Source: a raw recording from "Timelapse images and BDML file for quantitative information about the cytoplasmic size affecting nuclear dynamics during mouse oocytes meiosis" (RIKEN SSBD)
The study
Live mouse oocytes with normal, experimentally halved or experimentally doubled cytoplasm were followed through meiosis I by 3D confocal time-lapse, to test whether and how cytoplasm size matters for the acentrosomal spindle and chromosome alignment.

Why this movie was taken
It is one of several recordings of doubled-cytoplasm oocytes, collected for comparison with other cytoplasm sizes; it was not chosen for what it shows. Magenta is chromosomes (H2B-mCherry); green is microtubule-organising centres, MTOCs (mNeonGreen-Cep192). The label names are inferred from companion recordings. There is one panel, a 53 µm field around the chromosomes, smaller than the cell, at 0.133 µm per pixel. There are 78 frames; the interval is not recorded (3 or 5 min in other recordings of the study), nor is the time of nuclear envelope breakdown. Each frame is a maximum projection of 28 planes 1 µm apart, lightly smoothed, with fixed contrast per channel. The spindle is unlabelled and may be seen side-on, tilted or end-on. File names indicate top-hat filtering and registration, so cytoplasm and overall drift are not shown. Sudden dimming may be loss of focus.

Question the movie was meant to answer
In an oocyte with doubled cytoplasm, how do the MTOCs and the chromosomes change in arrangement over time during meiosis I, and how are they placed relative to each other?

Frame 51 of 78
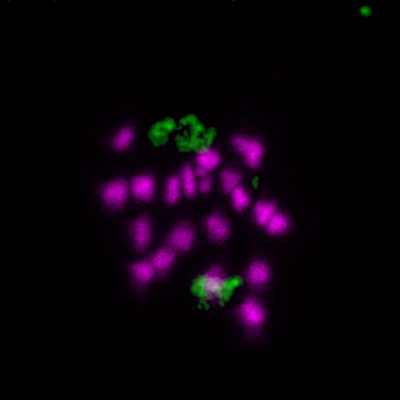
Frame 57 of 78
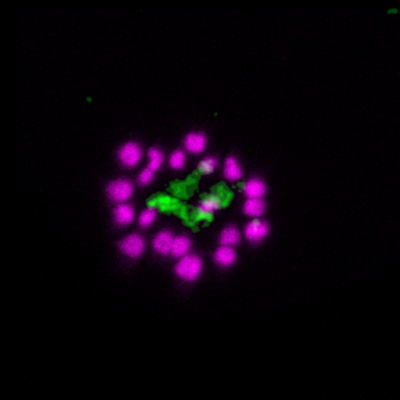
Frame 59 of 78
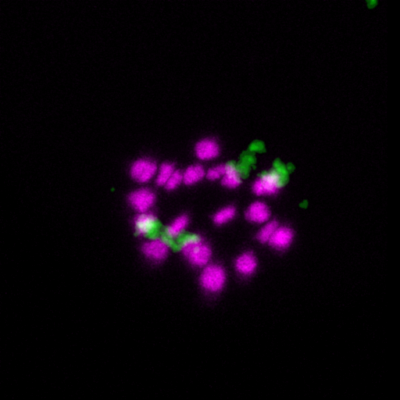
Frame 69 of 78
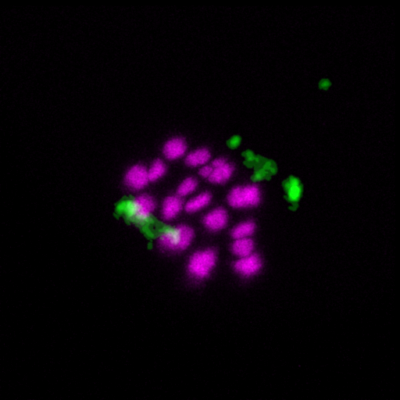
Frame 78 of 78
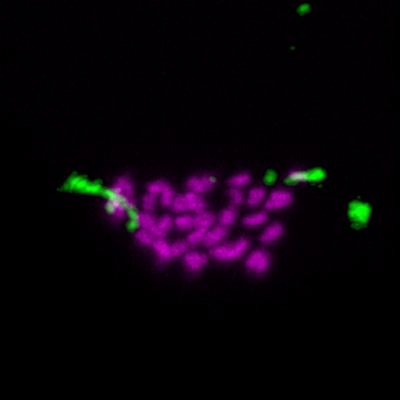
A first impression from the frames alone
Probable anaphase I onset from a deep, never-flattened belt, with chromosomes spread from pole to pole and no central gap. In side-on views (frames 71-75) the bivalents form a belt about 14-16 µm deep, not a plate. By frame 78 the array is about 23-24 µm long and resolves into well over 20 smaller, dimmer bodies, more than 20 bivalents can supply. Some already overlap MTOCs at both ends while others fill the middle. Homologues released from a deep belt would start at different distances from each pole. A normal anaphase could therefore look disordered, or segregation could really be uncoordinated. Separase activation without tight alignment would fit a weak checkpoint in a large cytoplasm, but only one frame shows it and no normal-volume oocyte is in this movie.

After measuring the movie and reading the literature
One doubled egg cell divides from loose band
In one double-volume mouse egg cell out of four examined, the chromosome pairs very probably began to separate in the last one or two frames while still in a thick, loose band, and the apparent disorder with no central gap can be explained by an early view of a loose band coming apart.

Homologous chromosomes usually gather on a fairly flat plate before they part in meiosis I. The first reader suspected that this doubled oocyte entered anaphase without one and ended in a disordered spread. What cannot be tested here comes first: attachment, checkpoint and separase activity have no label, the frames are projections without z, no later frame exists, and the one control is sampled 1 in 6.

Anaphase onset itself is well supported. Between frames 77 and 78 the set lengthens along the spindle from 15.1 to 23.4 um, mean brightness falls from 123 to 90 and peaks rise from 30 to 39. L14, which plainly divides, shows the same change: 27 to 39 peaks, brightness 112 to 89. Two supports are weaker than they look. Median body share had already fallen by frame 77, and total signal fluctuated beforehand. The onset does not rest on one frame: in 77 a lone body with 1.6% of the signal, less than the smallest bivalent (2.4%), already lies toward the split pole. The control also shows a leading body.

The belt was loose in this oocyte, 1 of 4 doubled. Projected depth was never below 11.2 um in frames 60-77, while the other three doubled oocytes and the control reached 8.2-8.7 um. Projection could have produced part of this: tilt alone can explain frames 71-74, though hardly 76-77. L14 also deepened to 11.9 um just before dividing, so stretching may contribute. The count speaks against a rule for doubled cytoplasm.

The missing gap need not mean disorder. Moving copies of the frame-76 profile apart fits frame 78 best at 5.25 um each way and predicts a filled middle; the same model gives the empty gap of L14 at 8.75 um. The fit is imperfect: it predicts a middle density of 0.89 where 0.59 is seen. L3 frame 82 and the tilted control frame 17 also lack a gap in their first separating frame. Staggered release is thus a sufficient reading (inference); real disorder or a tilted view hiding a gap is not excluded.

Nothing here is new in kind. Meiosis I proceeding despite a few misaligned bivalents is established, and a paper citing the probable source, which could not be opened, reports impaired spindle assembly, error risk and a diluted checkpoint in large cytoplasm. What remains is one measured example. Next: 3D tracking of frames 70-78 in the deposited stacks, and belt depth just before separation across many oocytes of each size.

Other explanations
1. Twenty intact bivalents from a new angle: about 0.06. Against: visibly more and smaller bodies, brightness drop, a lone sub-bivalent body already in frame 77. For: the spindle did turn repeatedly earlier, and projected pole distance rose from 26.7 to 30.4 um in the same step, which could be rotation into the plane as well as elongation.

2. Focus loss or bleaching: about 0.02. Bodies are sharply resolved and green falls only from 366 to 328.

3. Projection or tilt makes the depth: about 0.3 for the depth claim. If the true spindle is 30.5 um, a tilted 8.4 um plate would project 11.3 um in frame 71 (observed 11.9) and 11.9 in frame 74 (observed 12.1), so tilt alone covers these. It gives 9.8 in frames 76 and 77, against 13.9 and 15.1 observed. Late depth may instead be stretching just before separation: L14 deepened from 8.4 to 11.9 um in its last ten frames at near-constant pole distance. Tilt could also fill a real gap in frame 78; without z this cannot be excluded.

4. Uncoordinated segregation or misattachment: about 0.15. For: one small homologue leads, the staggered-start model fits imperfectly. Against: the EF control also has an isolated leading body in its separating frame, and staggered starts predict a filled middle.

5. Weak checkpoint letting anaphase start without alignment: compatible, untested. Against it as a rule of volume: 3 of 4 doubled oocytes compacted further.

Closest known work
NEAREST: PMC3898714 (passages opened) states that meiosis I is unaffected by rare achiasmatic chromosomes or misaligned bivalents and that the checkpoint response to a few is weak. Same: anaphase without full alignment is already known. Differs: normal volume, genetic perturbations. What is left as new: one doubled-volume example with belt depth and the gap-free early anaphase measured.

Others:
- PMC12800424 (passages opened): cites the source paper for impaired spindle assembly, segregation risk and diluted checkpoint in large cytoplasm; the study itself is on embryos.
- PMC3220673 (passage opened): about 8 kinetochores hold the checkpoint on; discusses univalents escaping at anaphase I. No volume change.
- PMC12457643 (passages opened): Kif11-reduced oocytes fail to align and are delayed or blocked, the opposite outcome.
- PMC13192740 (passage opened): lagging in anaphase I of juvenile oocytes; similar picture, different cause.
- PMC7253481 (passages opened): same laboratory; how it defines anaphase I onset.

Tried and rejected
- Body counts as proof of 40 homologues: the counter gives 21-30 on 20 bivalents, so only its jump, checked against L14, is used.
- Median body share as proof of splitting at frame 78: dropped, because it had already fallen by frame 77.
- Conserved total signal as strong proof: downgraded, because the total varied from 845 to 1069 in frames 71-77.
- Depth from oblique frames 60-61, 65-69 and EF control 14-17: not used, since the short pole distance shows tilt.
- Missing gap as evidence of disorder: the shift model predicts no gap from a loose belt.
- Bleaching or focus loss.
- Not run: halved oocytes (none offered); 3D tracking (only projections available).

